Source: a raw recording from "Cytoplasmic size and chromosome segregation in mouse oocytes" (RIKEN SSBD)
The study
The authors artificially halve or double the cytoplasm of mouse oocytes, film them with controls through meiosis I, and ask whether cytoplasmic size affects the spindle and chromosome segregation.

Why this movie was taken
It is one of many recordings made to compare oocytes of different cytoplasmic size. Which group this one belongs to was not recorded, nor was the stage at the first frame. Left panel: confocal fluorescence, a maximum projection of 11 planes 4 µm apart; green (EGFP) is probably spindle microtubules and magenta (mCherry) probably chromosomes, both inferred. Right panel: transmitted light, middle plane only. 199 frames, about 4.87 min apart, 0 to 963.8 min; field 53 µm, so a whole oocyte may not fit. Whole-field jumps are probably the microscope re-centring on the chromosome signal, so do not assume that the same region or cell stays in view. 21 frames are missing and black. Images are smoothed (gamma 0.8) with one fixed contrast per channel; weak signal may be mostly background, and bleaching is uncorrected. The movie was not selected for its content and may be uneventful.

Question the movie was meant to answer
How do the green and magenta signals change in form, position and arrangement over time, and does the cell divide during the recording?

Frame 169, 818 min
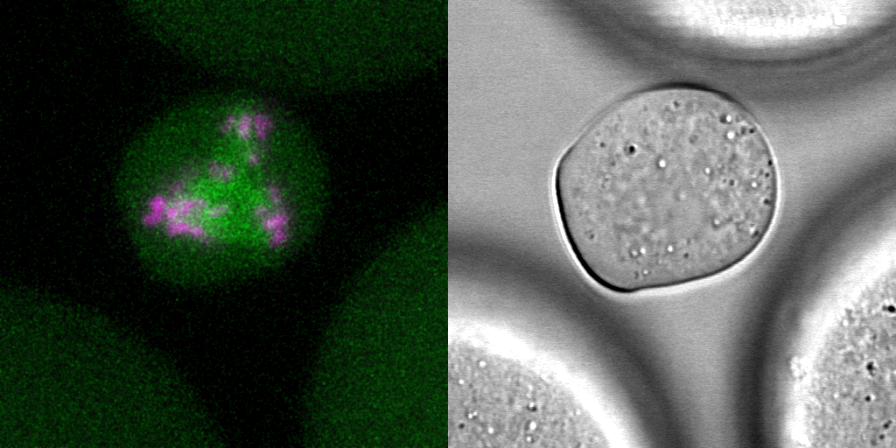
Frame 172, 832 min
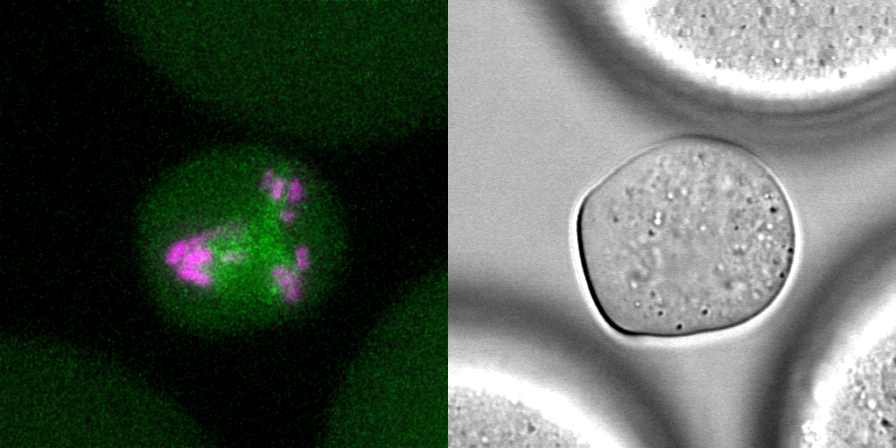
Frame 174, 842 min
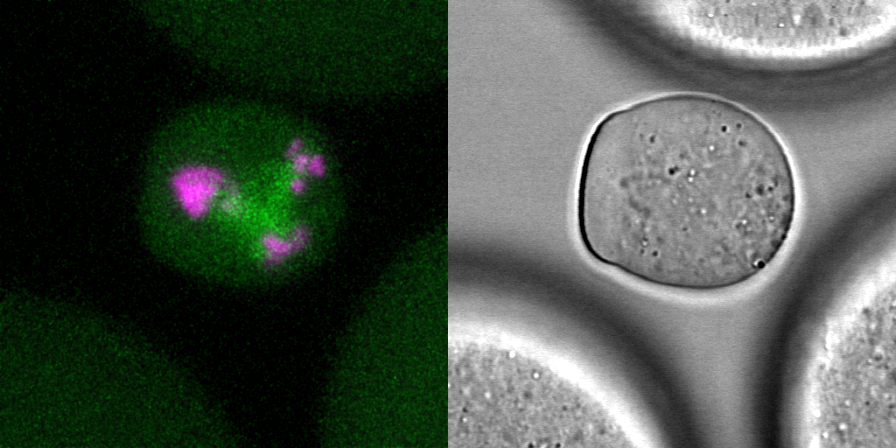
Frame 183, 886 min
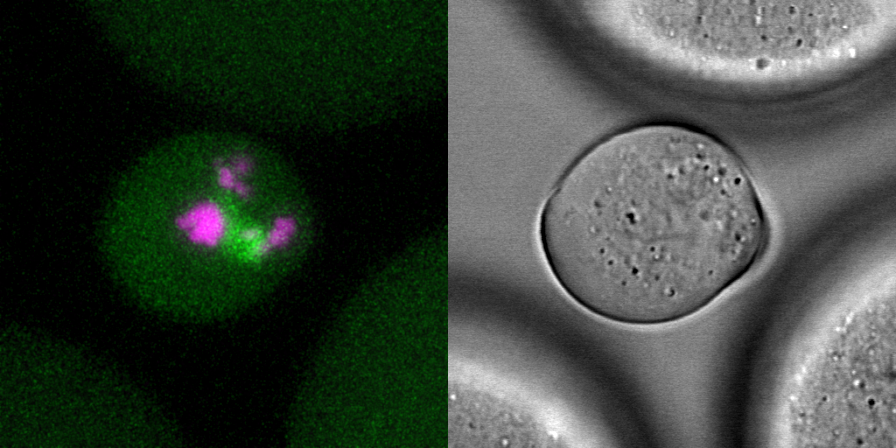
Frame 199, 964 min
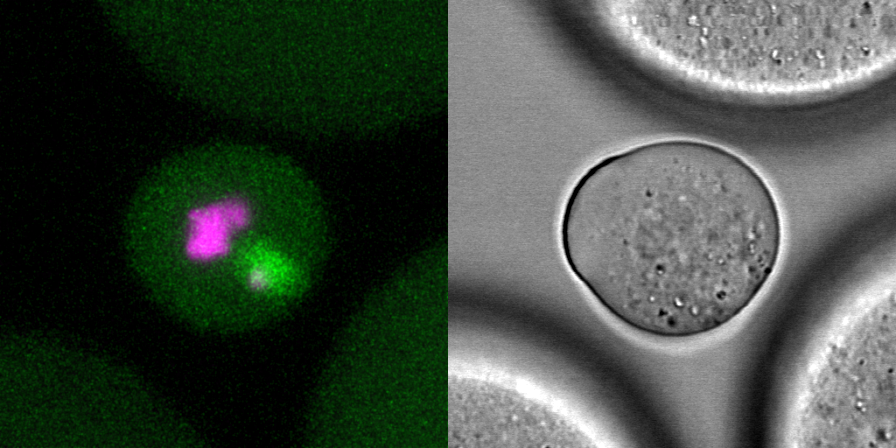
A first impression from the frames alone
Microtubules regrow around a tiny chromatin body, not around the large chromosome mass. Seen: the array almost disappears at 905 min. By 935–964 min a microtubule ball encloses one small, pale chromatin body, while the much larger and brighter mass has no obvious microtubules of its own. A similar small pale body lies in or next to the densest microtubules at 832, 852, 881 and 886 min, so it may be one persistent object, although identity through 896–910 min is not proven. Established: chromatin promotes microtubule assembly through RCC1/Ran-GTP and the Aurora B complex, so more chromatin should usually not mean fewer microtubules. Inference: the mass may have lost nucleating activity (M-phase exit or a pyknotic state), or the small body may carry the cell's main MTOC or the only chromosome still attached. Two microtubule-organising states would then coexist in one small cytoplasm.

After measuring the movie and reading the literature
Microtubules beside, not on, a polar body's chromosomes
In one mouse polar body whose chromosomes pulled apart three ways and then clumped, the microtubules shrank and partly came back as a ball beside the clump with a stray bit of chromatin in it, either a remodelled spindle remnant or new growth near that bit.

Two tests the claim needs could not be run: z planes are not in the files, and no markers show midzone, kinetochores, MTOCs or cell-cycle state. A third went against my first reading. Intact meiosis I spindles in three movies change their projected green by at most 1.31-fold over ten frames, whereas this polar body changes 3.4-fold and then rises 2.35-fold. The loss and partial return of microtubules is therefore probably real, although a thin sheet turned edge-on could contribute.

What is seen, in one polar body: until about 818 min its chromosomes sit in a microtubule array. They sort to three corners, and the largest group becomes compact and bright while green over it falls to about cytoplasmic level by 847 min. The remaining green lies between the groups. It narrows to a bar at 905 min with 29% of its former excess, reappears as two lobes at 910-920 min and merges into a 6-7 µm ball with 68% by 925 min. A small chromatin body overlaps the ball in 7 of 7 late frames. The mass stays at 1.18-1.23 times cytoplasm. The cell does not visibly divide, but carries a moving surface bulge from about 886 min.

A large microtubule-free chromatin mass is not a paradox. All 4 movies show compact, bright chromatin beside a bright midzone at meiosis I telophase, measured in three. The reader's M-phase-exit option fits this, although it is inferred.

Is the ball organised around the small body? The evidence divides. For: the left lobe is centred within 0.4-0.6 µm of it in 2 frames, and green there ranks high in 3 of 7 late frames. Against: the parent array never vanished, a second lobe forms beside the right cluster, the body's position in the merged ball is no different from chance, and green there is low or middling in 4 of 7 frames. Whether one body persists is unresolved, because two small pieces are visible at 881-896 min.

I hold a remodelled central-spindle remnant with a trapped chromatin piece at 50%, regrowth around the body at 25%. A maximum projection of planes 4 µm apart could produce the apparent enclosure, and frame 192 is missing during merging.

Other polar bodies do not repeat it: other2 and other4 stay dispersed, and other3 follows a large cell with an ordinary spindle. The nearest paper opened, PMC6680117, describes lagging chromatids in mouse anaphase II. New here is one case of this in a first polar body. The source paper itself could not be read.

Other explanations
1. Local regrowth around the small body (about 25%). For: return after a real-looking dip; left lobe centred within 0.4-0.6 µm in 2 frames; body inside the ball in 7 of 7 late frames and on high green in 3 of 7. Against: never a full loss of the parent array; a second lobe beside the right cluster; position in the merged ball no different from chance; low or middle green in 4 of 7.
2. Acentriolar MTOC cluster that gathers microtubules, body attached or there by chance (about 15%). For: compact, round, persistent ball and merging lobes. Against: no label; overlaps with the others.
3. Dying polar body with pyknotic chromatin (about 10%). For: end of a 16 h recording, condensed chromatin, and a broad moving surface bulge from 886 min on. Against: ordered segregation first, no fragmentation. The bulge may equally be cortical contraction.
4. Projection: with 4 µm planes the body may lie above or below the ball, so 'inside' is unproven; a thin sheet turned edge-on could make part of the dip. It cannot remove a microtubule shell from the mass.
5. Bleed-through, saturation, splicing: unlikely. The body is focal in red without the same shape in green. The mass nears the red ceiling. Frames 170, 171, 179 and 192 are missing; 192 hides part of the merging.

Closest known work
Nearest opened: PMC6680117 (passages): lagging chromatids at the midzone in mouse anaphase II, 15 laggards in 10 oocytes, no micronuclei. Same: mouse female meiosis, H2B-mCherry, laggards at the midzone. Differs: secondary oocyte, bipolar, laggards segregated; first polar body only called deteriorating.
PMC7289584 (opened, passages): review; lagging chromosomes near the spindle equator in telophase form micronuclei, and midzone Aurora B or spindle microtubules may delay their envelope. Differs: somatic or fly cells.
PMC7253481 (opened, passages): same laboratory; PRC1 at the midzone in mouse anaphase I. No polar body data in passages read.
PMC7162913 (opened, no match). PMC5814256 and PMC5430445 (not opened, abstracts).
Left as new: one mouse first polar body with a tripolar anaphase-like event, a microtubule dip and partial return, and a ball holding one chromatin piece. Not found in print within limited searches.

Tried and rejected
My first reading, that the array only turned in projection, was weakened by the control in a check. Two earlier controls failed because the reference area fell inside large spindles or stopped with an error after some movies; other3 was unusable in a check. The radius-matched cytoplasm test was contaminated by the array after 871 min. One persistent body: unresolved. Green per red for each body was not used (saturation, focus, projection). Tracking in single planes is impossible with these files. My earlier 'smooth outline' was wrong: the cell has a moving bulge. Ten searches were made.

